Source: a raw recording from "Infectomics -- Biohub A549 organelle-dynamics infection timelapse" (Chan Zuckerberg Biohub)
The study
The archive films live A549 human lung adenocarcinoma cells carrying fluorescent reporters, in 3D over time on Mantis, a combined label-free and light-sheet microscope, with or without virus. With this marker there are 45 Zika fields (MOI 5, five wells) and 9 uninfected control fields (one well).

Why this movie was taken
It is one of many fields collected to follow organelles during infection, and was not chosen for what it shows. Condition: Zika virus, MOI 5. Left panel: fluorescence, green = SEC61B (endoplasmic reticulum), magenta = pAL17 (viral infection reporter). From general knowledge, not the record, flavivirus sensors of this kind are anchored in the endoplasmic reticulum and move into the nucleus once the viral protease cuts them. Right panel: label-free phase of the same field, one plane. 57 frames, 30 min apart, 5 to 33 h after infection (taking the archive's 'hours post perturbation' as the first frame); 0.260 µm per pixel. Frame 9 is empty (black). Fluorescence is a projection that may miss part of the cells' depth, shown with gamma 0.7; the brightest parts can saturate. Contrast is fixed; bleaching, drift and focus are uncorrected. Fields of one well can overlap.

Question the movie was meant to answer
Do the distribution and brightness of the endoplasmic reticulum marker and the infection reporter, and the shape and number of the cells, change over this period, and if so when and in which cells?

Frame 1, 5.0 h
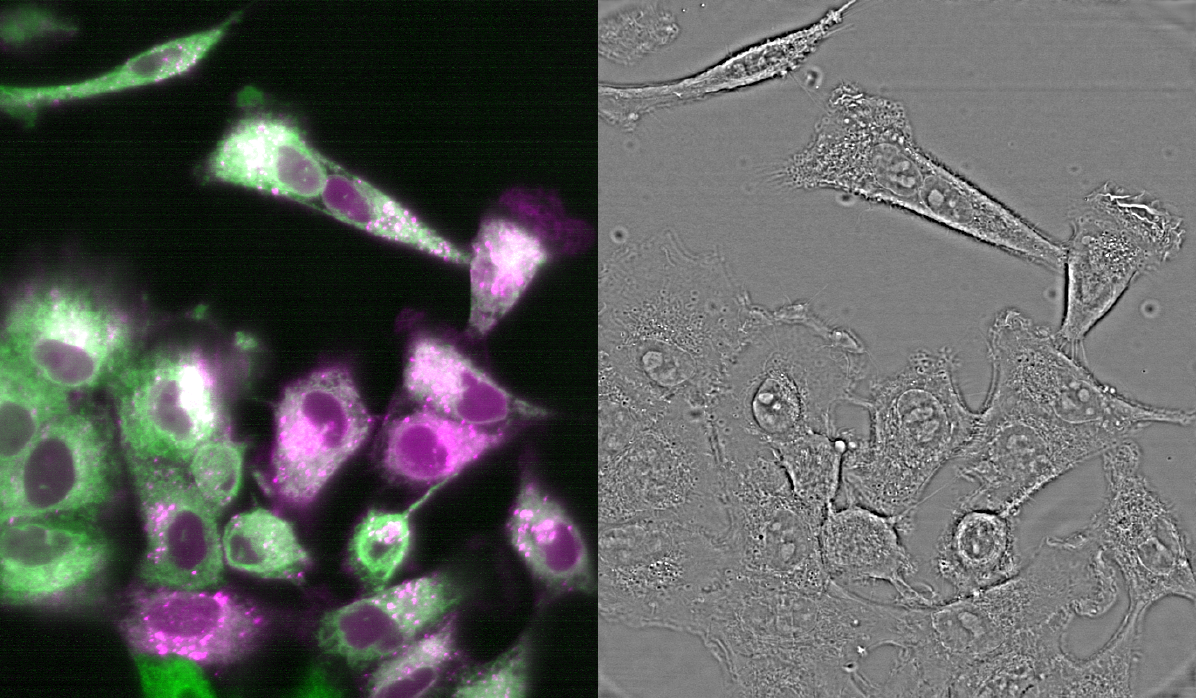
These are A549 lung cancer cells, a loose epithelial sheet beside a few elongated, separate cells, exposed to Zika virus about five hours ago. SEC61B belongs to the translocon, the channel through which ribosomes feed new proteins into the endoplasmic reticulum (ER). Zika depends on this organelle: its RNA is translated there into one polyprotein, which viral NS2B-3 and host proteases cut, and replication then remodels the ER membranes. If pAL17 works like related sensors, viral cleavage should release it from the ER into the nucleus, so its redistribution would time infection cell by cell.

For now the cells look healthy. The ER is densest on one side of each nucleus, thins into a network toward the edge, and outlines several nuclear envelopes. Phase shows intact nuclei with nucleoli, spread ruffling margins, and only one clearly compact, rounded cell. pAL17 overlaps the ER and also sits in bright puncta, possibly endosomes, lysosomes or aggregates. Many nuclei already carry diffuse reporter, usually weaker than the cytoplasm around it. Since viral protease is usually scarce this early, that is probably baseline leakage or uncleaved background, though early cleavage cannot be excluded. Expression of both markers varies widely between neighbours, so each cell must be compared with itself over time.

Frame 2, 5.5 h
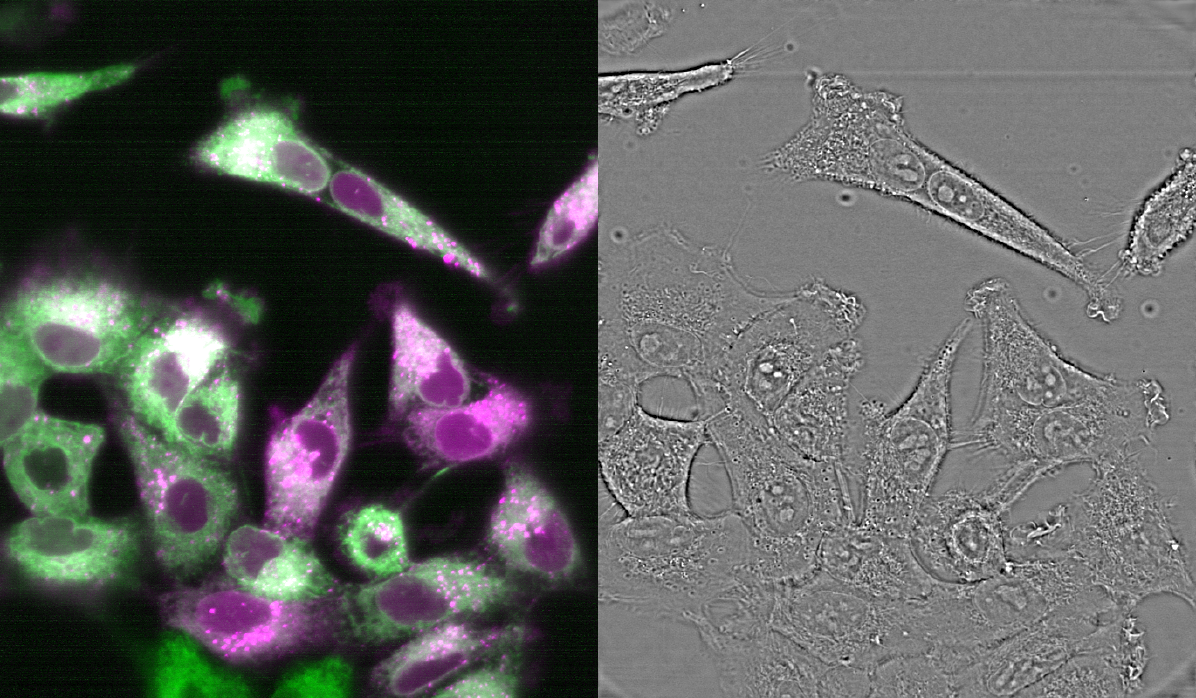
The cells are mainly moving and changing shape, with no clear sign yet of the virus acting on the ER. The small cell that touched the long spindle's tip has pulled away toward the edge of the field. Thin fibres remain at both ends of the break and the freed tip now ruffles, as expected when an adhesion gives way and actin-driven protrusion restarts. In the sheet, a cell on the left has drawn in its borders, opening rounded gaps beside it, while a central cell has stretched into a tapered extension. A549 cells shift like this without infection, so motility alone says little about Zika.

The ER moves with each cell body and stays densest beside the nucleus, pressing into several indented nuclei. pAL17 puncta persist, and nuclear reporter shows no consistent rise relative to cytoplasm, which fits the baseline reading. The compact cell stays round with a thinner tether to its neighbour, but its ER ring and puncta are intact, so it is not visibly dying.

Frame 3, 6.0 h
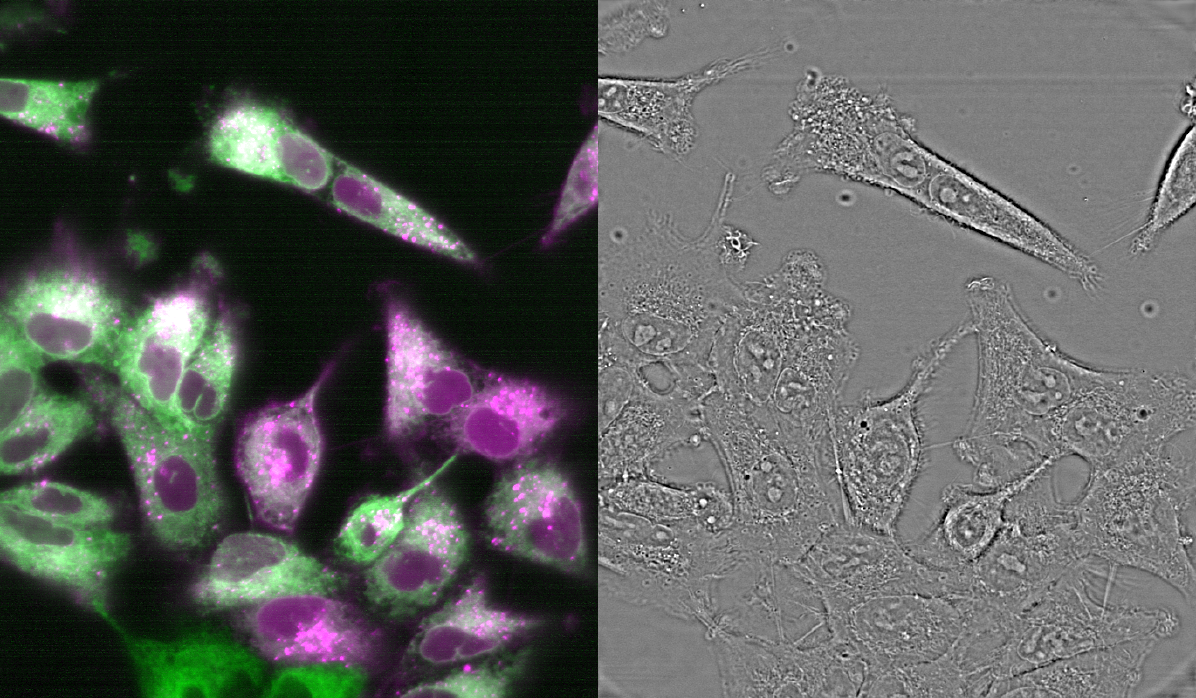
The cells are still reshaping by adhesion and contraction, and neither marker yet shows a clear response to Zika. The central tapered cell has pulled its body in and rounded, leaving its long extension as a thin process toward its neighbour. Its nucleus is still intact, so this may be actomyosin contraction outpacing release of the far contact, or the first rounding before mitosis. The long spindle's freed tip has lost its ruffle and narrowed to a point with fine fibres, so the protrusion seen earlier was brief. On the left, cells have moved back into the gaps, which have shrunk.

The compact cell is no longer round: it has elongated along its tether, now thicker and filled with SEC61B, so ER reaches well into it. This argues further against early death.

One small cell's nucleus has gone from notched to deeply cleft, with SEC61B lining the fold, probably from mechanical squeezing as the cell narrows. pAL17 stays in the ER and puncta, without a consistent nuclear gain, so cleavage remains undetected.

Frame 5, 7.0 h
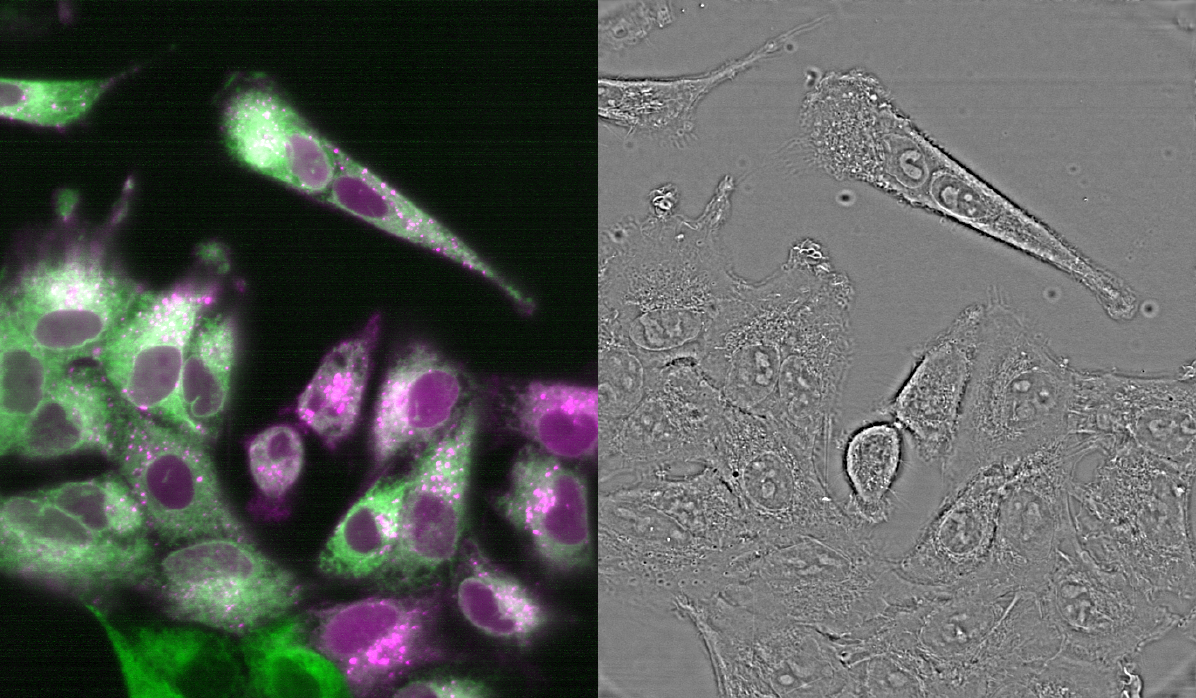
The central tapered cell has divided, so its rounding at 6.0 h was most likely the approach to mitosis. It first became a sphere on a thin retraction fibre, with SEC61B and pAL17 ringing a dark central zone, probably condensed chromosomes that exclude the ER. Half an hour later two smaller cells lie joined at a narrow contact, likely the midbody region. Both inherited ER and pAL17 puncta, and one appears to have more puncta. The upper daughter is already flattening, while the lower stays compact. Infection, if present in this cell, has not blocked division. Because mitosis opens the nuclear envelope, any nuclear pAL17 in these daughters will be a poor sign of cleavage for now.

The formerly compact cell has lost its tether and spread beside its neighbour, confirming recovery. The long spindle has extended its tip. Elsewhere pAL17 shows no consistent nuclear gain.

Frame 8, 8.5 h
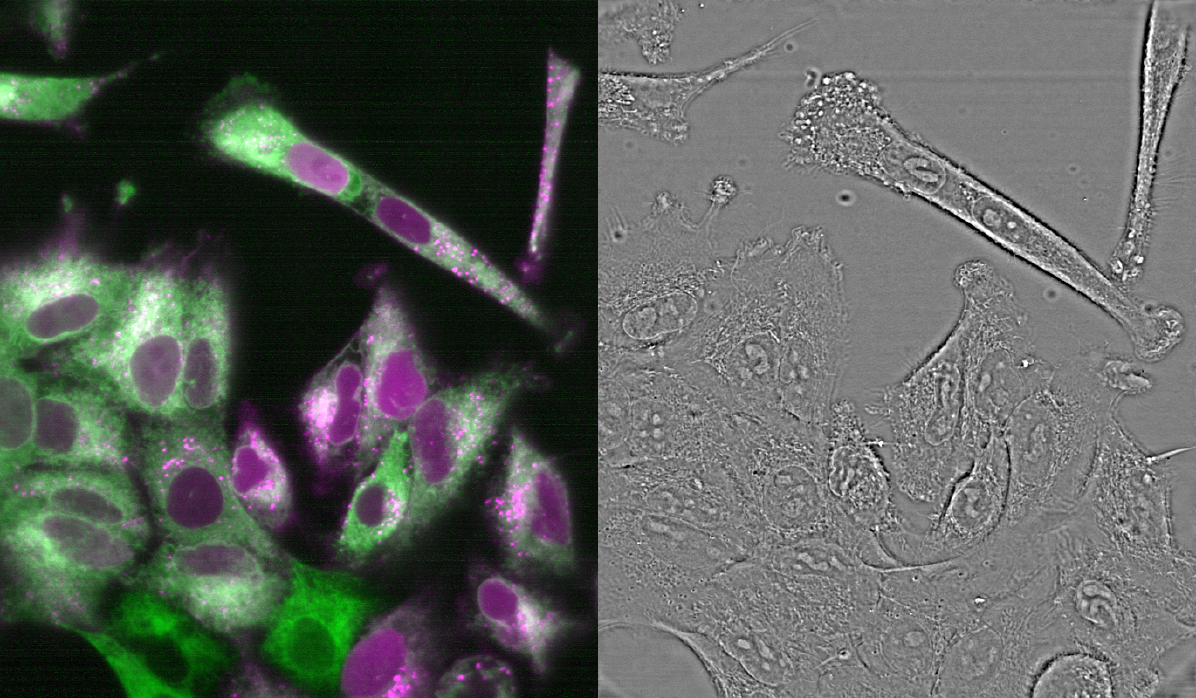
The two daughters are leaving mitosis and becoming separate interphase cells. The upper one has flattened against its neighbour, and the lower has spread and moved to the sheet on its left. A thin strand between them, still visible at 8.0 h, is no longer apparent, so abscission is likely but not proven. Their nuclei have reformed with some pAL17, still below the cytoplasm around it, as reporter trapped or reimported after mitosis could explain.

More interesting, pAL17 is entering nuclei of cells not seen dividing. The long spindle is probably two cells end to end, since its nuclei have moved apart and the halves differ in marker balance. In the upper one, nuclear pAL17 has climbed from about 0.6 of the nearby cytoplasm at 5 h to 1.3, and in the upper daughter's neighbour from about half to equal. The small cell with the cleft nucleus stays near 0.6, like most of the left-hand sheet. This could be the first patchy protease activity: a related dengue sensor begins entering nuclei at about 8 h (PMC9640912). Nuclear rounding or thicker cell bodies could contribute, so it needs to persist. SEC61B still forms ordinary perinuclear ER.

An elongated cell has entered and reached the spindle's tip. At the lower edge, a cell has rounded and its pAL17-filled nucleus, intact at 8.0 h, has given way to a dark zone, so it is probably in mitosis.

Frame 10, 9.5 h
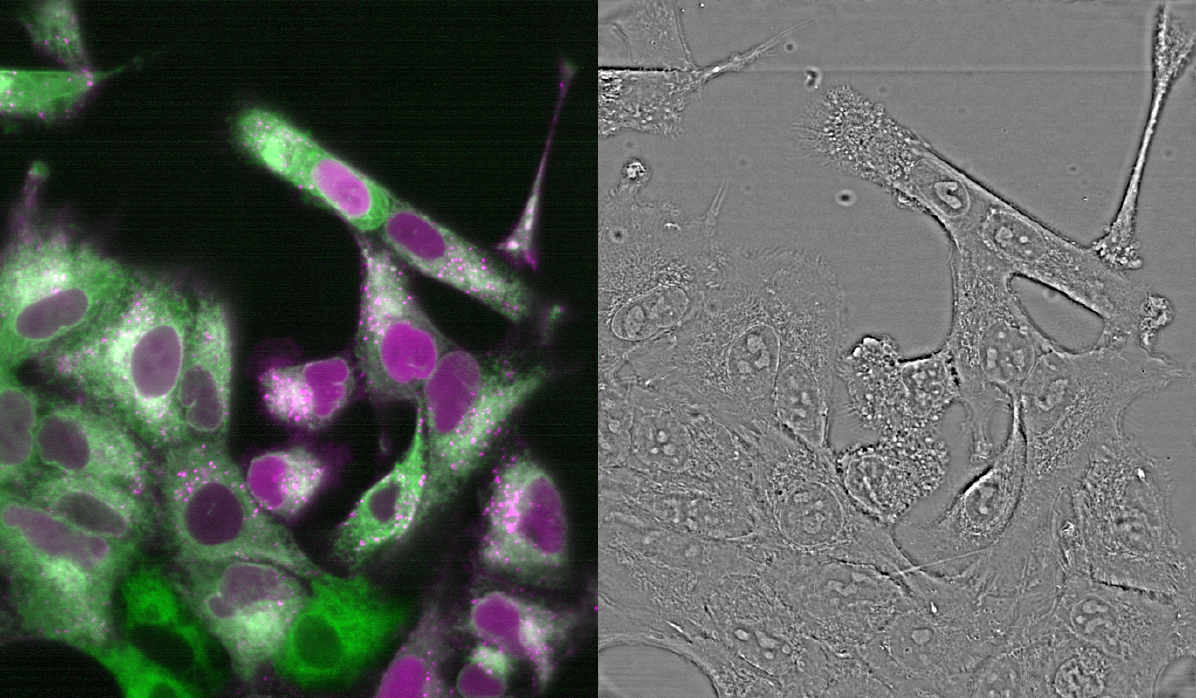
The cells near the sheet's edge are still exchanging contacts, while the patchy nuclear pAL17 persists and strengthens. The upper daughter has pulled off its neighbour and contracted, and its long, narrow nucleus is now short and deeply notched, probably because the cytoskeletal load on it changed. The lower daughter is compact too. Both keep dense perinuclear ER and have ruffling margins, so they look motile rather than dying. The abandoned neighbour has reached up and joined the spindle pair, enclosing a gap.

This neighbour's nucleus keeps strong pAL17, now about 1.5 times its cytoplasm, although its cell body has stretched, and the upper spindle cell's nucleus has reached about twice its cytoplasm. Most left-hand sheet nuclei remain weak. Each riser has gained against its own cytoplasm, so protease cleavage is now more plausible than unequal expression.

In the upper spindle cell, the small SEC61B-rich pocket beside the nucleus has widened into a layered crescent: possibly ER stacked or compressed against its partner, but not evidence of viral remodelling. The rounded lower-edge cell again has a pAL17-containing nucleus, under a dense SEC61B cap. Loss and return of the nuclear signal within about an hour supports mitosis, although no division was seen.

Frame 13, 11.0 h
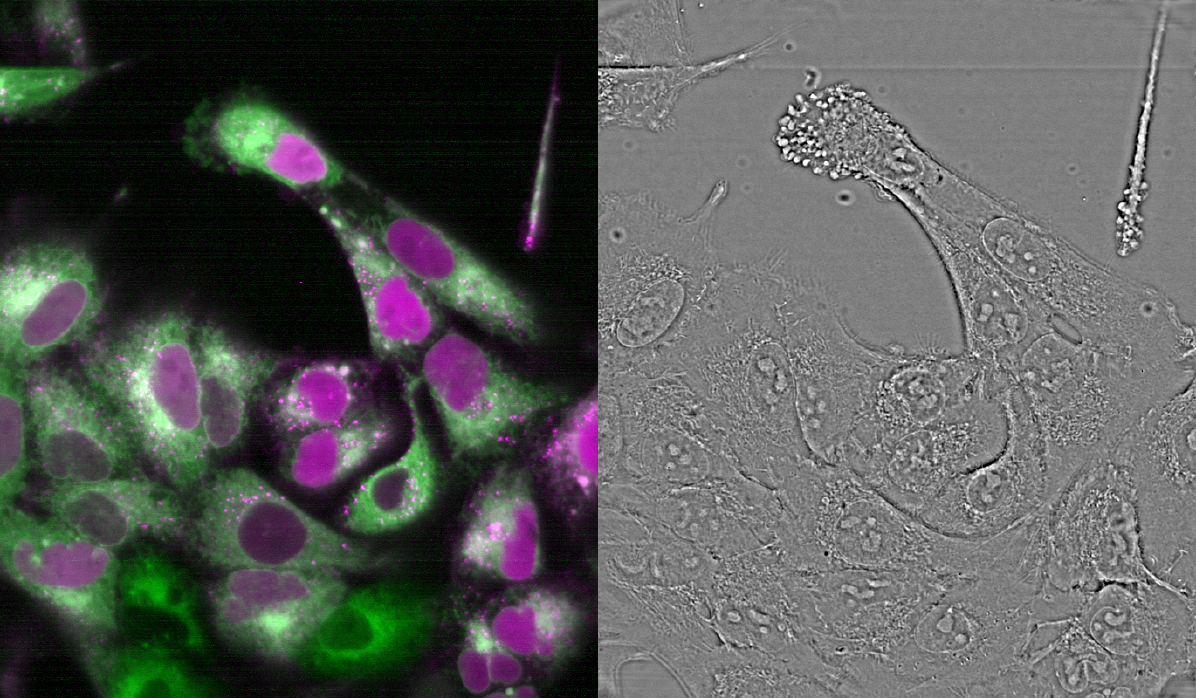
The sheet's edge is closing up. Both daughters have spread and fill the bay between the left sheet and the spindle group, while the enclosed gap has shrunk to a slit, consistent with lamellipodial spreading and new cell-cell contacts. The upper daughter's notched nucleus became round as the cell flattened, supporting reversible mechanical deformation.

The upper spindle cell pushed out a smooth, SEC61B-positive flap at 10.0 h, which by 11.0 h had broken into a cluster of blebs. Its body shortened and its layered ER crescent thinned as the two nuclei moved apart, so that crescent was probably compression or packing. Blebbing can reflect contractility or early injury, but its nucleus is intact.

Nuclear pAL17 stays high in the daughters and their neighbour, and in the left sheet one lobed, indented nucleus now looks brighter. That is suggestive of spreading cleavage, but folding could contribute. The neighbour's stretched process also acquired globules carrying both markers, possibly ER-derived aggregates or whorls.

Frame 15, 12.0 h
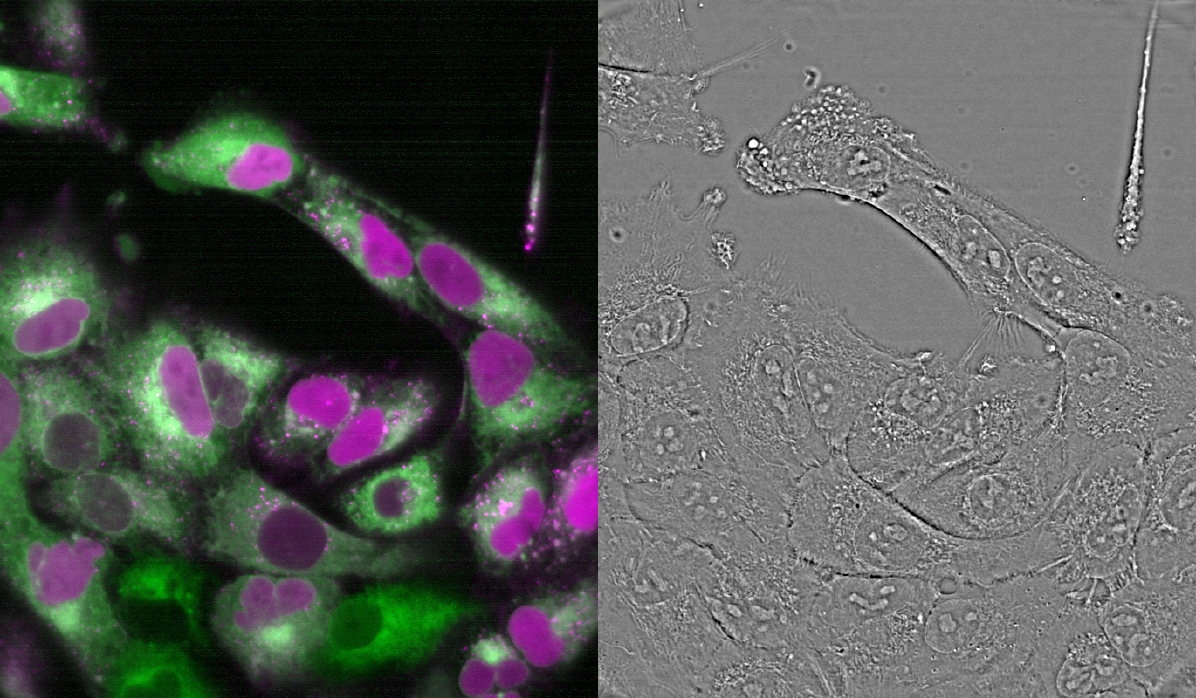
The cell group is pulling apart again while pAL17 builds up in more nuclei. The neighbour has slid up along the spindle cells, and the slit beside the daughters has reopened into a bay spanned by fine retraction fibres, so the closure I described at 11.0 h was temporary. The SEC61B-rich cell below lost its long process as that thinned to a strand, and its body rounded up.

The upper spindle cell's blebs largely subsided at 11.5 h, and it then pushed out a new lobe with a few blebs at its tip. Its intact nucleus and renewed protrusion favour cortical contractility over early death. Small SEC61B-containing bodies without nuclei now lie nearby, probably shed cell fragments of uncertain origin. The neighbour's globules have mostly shrunk, which weakens the stable-whorl idea.

Nuclear pAL17 is brighter in both daughters, now well flattened, and in the right-hand spindle-group cells. Thickening therefore explains it poorly, and protease cleavage becomes more likely. Several left-sheet nuclei remain dim, so any response is uneven.

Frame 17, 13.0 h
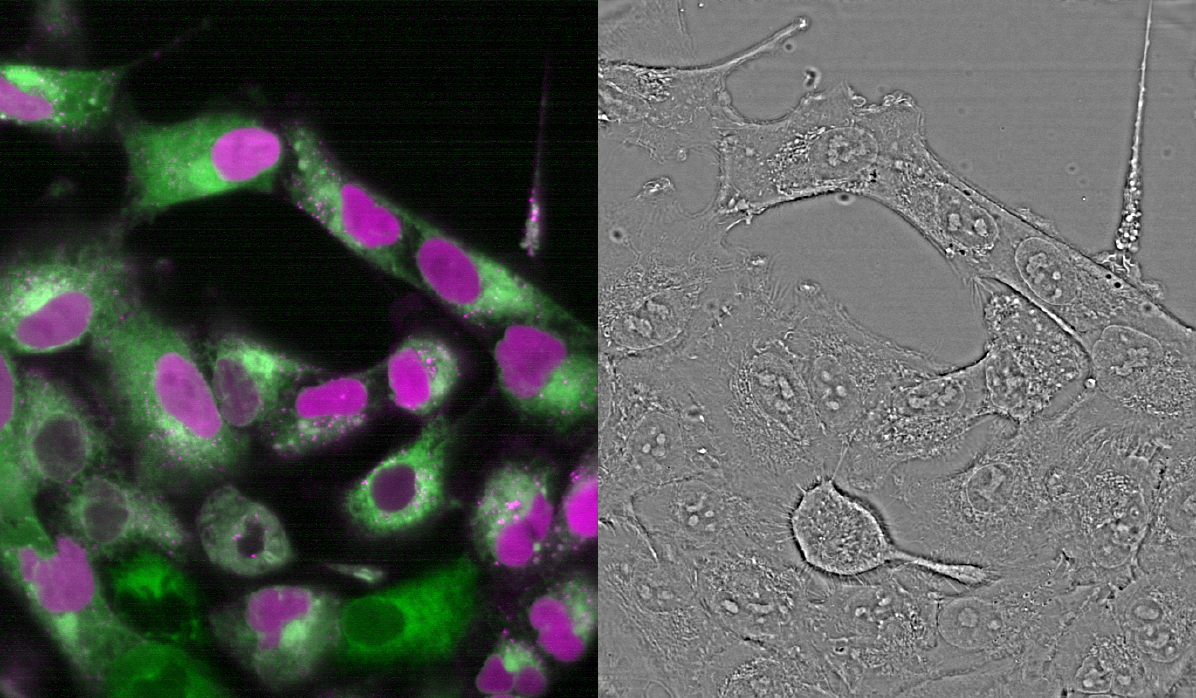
A sheet cell with weak nuclear pAL17 has probably entered mitosis. It was broad and flat at 12.5 h, but by 13.0 h it has become a sphere trailing one thin process, with SEC61B filling the body and the process's swollen tip. Its smooth round nucleus has given way to a smaller, irregular dark zone that excludes both markers, as expected of condensed chromosomes, though division is not yet seen. Its daughters would be a useful comparison: if they also become bright in the nucleus, mitosis itself may explain much of the signal in the earlier pair.

That pair has separated. One daughter has stretched toward the left sheet and the other has moved against the spindle group, so they now bridge the bay. Both keep strong nuclear pAL17.

The upper spindle cell blebbed again at 12.5 h, then spread into a broad lamella with a smooth oval nucleus, strengthening the case for reversible cortical contraction. Nuclear pAL17 remains uneven, with no clear new responders.

